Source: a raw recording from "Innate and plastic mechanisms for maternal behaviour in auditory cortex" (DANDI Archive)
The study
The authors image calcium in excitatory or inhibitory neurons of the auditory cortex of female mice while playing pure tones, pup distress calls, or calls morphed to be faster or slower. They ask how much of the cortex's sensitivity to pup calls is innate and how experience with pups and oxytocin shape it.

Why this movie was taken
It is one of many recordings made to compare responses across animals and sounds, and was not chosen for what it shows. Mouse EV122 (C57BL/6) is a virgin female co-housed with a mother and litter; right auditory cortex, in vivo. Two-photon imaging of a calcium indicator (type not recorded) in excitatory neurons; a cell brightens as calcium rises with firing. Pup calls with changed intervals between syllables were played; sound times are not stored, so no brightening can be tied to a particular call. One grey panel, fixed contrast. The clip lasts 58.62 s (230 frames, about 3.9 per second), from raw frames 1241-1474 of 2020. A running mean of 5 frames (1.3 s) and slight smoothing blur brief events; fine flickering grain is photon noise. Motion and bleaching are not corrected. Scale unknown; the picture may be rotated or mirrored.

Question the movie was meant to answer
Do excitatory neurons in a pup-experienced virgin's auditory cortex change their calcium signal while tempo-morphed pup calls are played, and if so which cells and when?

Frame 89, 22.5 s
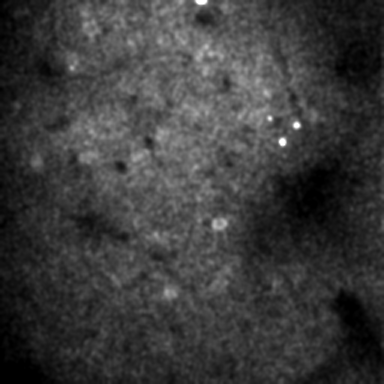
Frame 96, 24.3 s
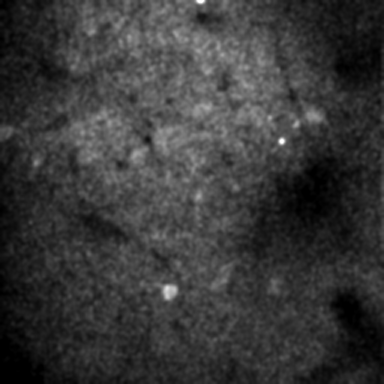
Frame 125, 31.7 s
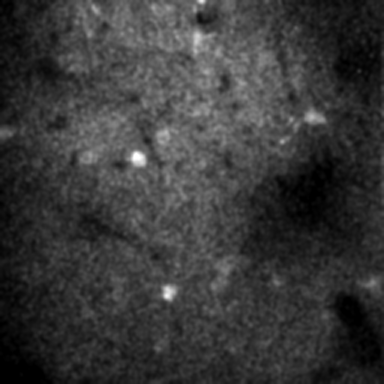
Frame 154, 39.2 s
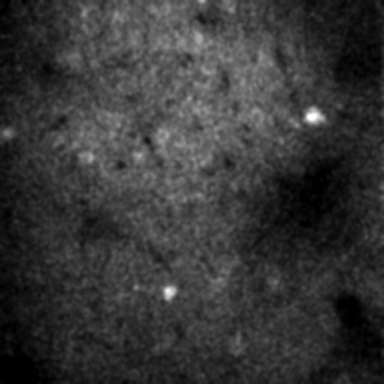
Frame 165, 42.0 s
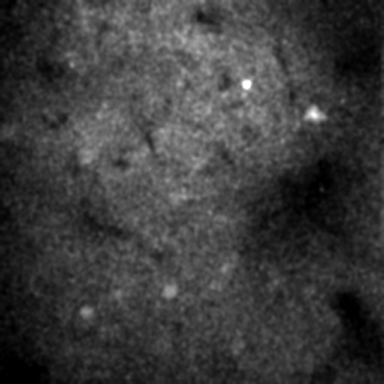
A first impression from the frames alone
Two distant neurons peak together for four successive cycles about 4.5 s apart. Seen: the notes time the lower cell's peaks near 25, 30, 34.5 and 38.7 s and the shadow-side soma's near 25.3, 29.7, 34.3 and 38.7 s, but never link them. The sheets agree: both are raised at 24.3-25.1 s, lower at 26.6-28.4 s, raised around 34-35 s, lower at 36.6 s and bright again at 38.4-39.2 s. The link is temporary: near 14.8 s only the lower cell is bright, near 9 and 48 s only the shadow-side soma. Inference: a shared slow input may pace both cells for about 15 s, perhaps call presentations or a spontaneous rhythm. The notes reject a common rhythm across all cells, but a rhythm confined to one pair would be missed by that test. The pair was chosen afterwards from few peaks, and the 1.3 s running mean widens apparent coincidence.

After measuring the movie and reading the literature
Two brain cells' shared peaks are probably chance
Two nerve cells far apart in a mouse's hearing cortex peaked at about the same moments four times in 15 seconds, but one shared peak is barely visible, a few other cell pairs match as well, and another recording of the same cells shows no clear link, so coincidence is the likeliest reading.

Not testable here: cause, sound pacing and unsmoothed timing, because raw frames and sound times are missing.

Two bright excitatory neurons, one beside the large vessel shadow and one isolated lower in the field, were said to pulse together for four cycles about 4.5 s apart. This is one pair in one episode.

The four paired peaks are there: 24.8, 29.4, 34.0 and 38.7 s against 24.6, 29.7, 34.3 and 38.1 s. They are less alike than their times suggest. The shadow cell's second peak is a small bump on a plateau, just when the lower cell has its largest event. In the third cycle the shadow cell starts 1.5 s earlier and climbs while the lower cell fades. Onset intervals run from 3.4 to 5.3 s.

Correlation is unremarkable: r = 0.33, p = 0.22, with 59 of 300 pairs higher. From 27 to 40 s it is 0.15, and it is stronger, 0.73, with the shadow cell 4.1 s later. Coincidence counts speak for a link: four peaks, p = 0.014-0.02, and three frame-tight onsets, p = 0.009 or lower. Those values assume a pair named in advance. With the known ensemble removed, 136 pairs contain one with so tight an onset match where 0.5 is expected by chance, and three with so extreme a peak match where 0.9 is expected.

One result goes against pure chance. Three of 136 pairs share four peaks against 0.375 expected, and several other cells rise near 23.8 and 37.6 s. Weak input shared by several cells is therefore a serious rival, at about 22%, but it is neither private to this pair nor a rhythm.

In another recording of the same field, rec_15980493, the two cells give r = 0.14 and chance-level onsets, although one window again reaches four coincident peaks, p = 0.04-0.056. The method finds real links there: centre and bottom-right cells give 0.77 and 0.89 in the two recordings.

Motion and neuropil do not explain the pair. Running-mean blur and choosing a 16 s excerpt may flatter it. Hints of timing at 20- or 40-frame spacing fail over all onsets.

I put chance overlap at about 70%. The record says nothing of this, and the source paper could not be opened. The nearest paper opened, PMC6968873, describes correlated modules and a stable core in auditory cortex; nothing established here adds to it.

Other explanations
1. Weak shared input to several cells at about 23.8 and 37.6 s, not private and not a rhythm (about 22%). For: onsets in the same frame; top and edge cells also rise at both times; field excess above. Against: 2 of 4 events; no clear repeat in 493.
2. Pacing by call presentations (about 4%). Sound times unavailable, so untested. Raw lengths 2,020 and 1,220 each equal 20 plus a multiple of 40, suggesting 40-frame, 10.24 s trials (inference only). The control ensemble's five rises in 493 all fall at phase 2-4 of 40, but its main-clip vector strength at 40 is unremarkable. For: within the episode, three of four lower-cell onsets fall at 15-16 or 36, about half a trial apart, and its onsets at 13.8, 23.8 and 33.8 s are at 17, 16 and 15; the shadow cell gives R = 0.52 at 20 frames, p about 0.11. Against: over all onsets neither cell is locked at 40 (main R = 0.21 and 0.13; 493 R = 0.23 and 0.02) and no other 20-frame test passes (p 0.61-0.91). The first draft's statement that the pair shows no repeat at 40 frames was too strong.
3. A rhythm private to this pair (about 3%). Against: uneven intervals, unmatched sizes, no repeat.
4. Motion, focus or neuropil artefact (about 1%). Regression leaves r unchanged and annuli do not follow the cells.

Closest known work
PMC6968873 (opened, passages read) is the nearest: spontaneous two-photon activity in mouse auditory cortex forms correlated modules, tested against a jittered null, with a small stable core over days. Same: pairwise calcium correlation in the same region with a shift-type null. Different: no claim about a brief pair-specific rhythm; spontaneous rather than call playback. What is left as new: nothing established; only an untested 16 s episode in one pair. PMC12685297 and PMC8354639 (not opened; search openings only): auditory ensembles that vary by trial, and the difficulty of inferring correlations from blurred calcium signals. PMC8387235 (opened, passages): co-housing, oxytocin and auditory cortex; nothing on this pair in the passages read.

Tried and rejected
Motion and image-quality regression (residual r 0.34, unchanged). Lagged correlation: zero lag 0.33, lag 16 frames 0.73. Population folding at 40 frames in 491, 537 and 470: no clear period, so the trial-length inference rests on frame counts and mainly on the ensemble in 493. Percent-of-range peak thresholds: the pair has 3, 3 and 1 coincidences at 10, 15 and 25%. Averaging and excerpting: the 5-frame mean widens peaks and can make events look simultaneous; the circular-shift null uses equally averaged traces, so it allows for that within this clip. Frame-exact timing cannot be recovered. Taking 234 of 2,020 frames, then choosing a 16 s window, could itself have produced the episode; the window choice is allowed for in the coincidence counts (best window in every shuffle), not in the in-window correlation.

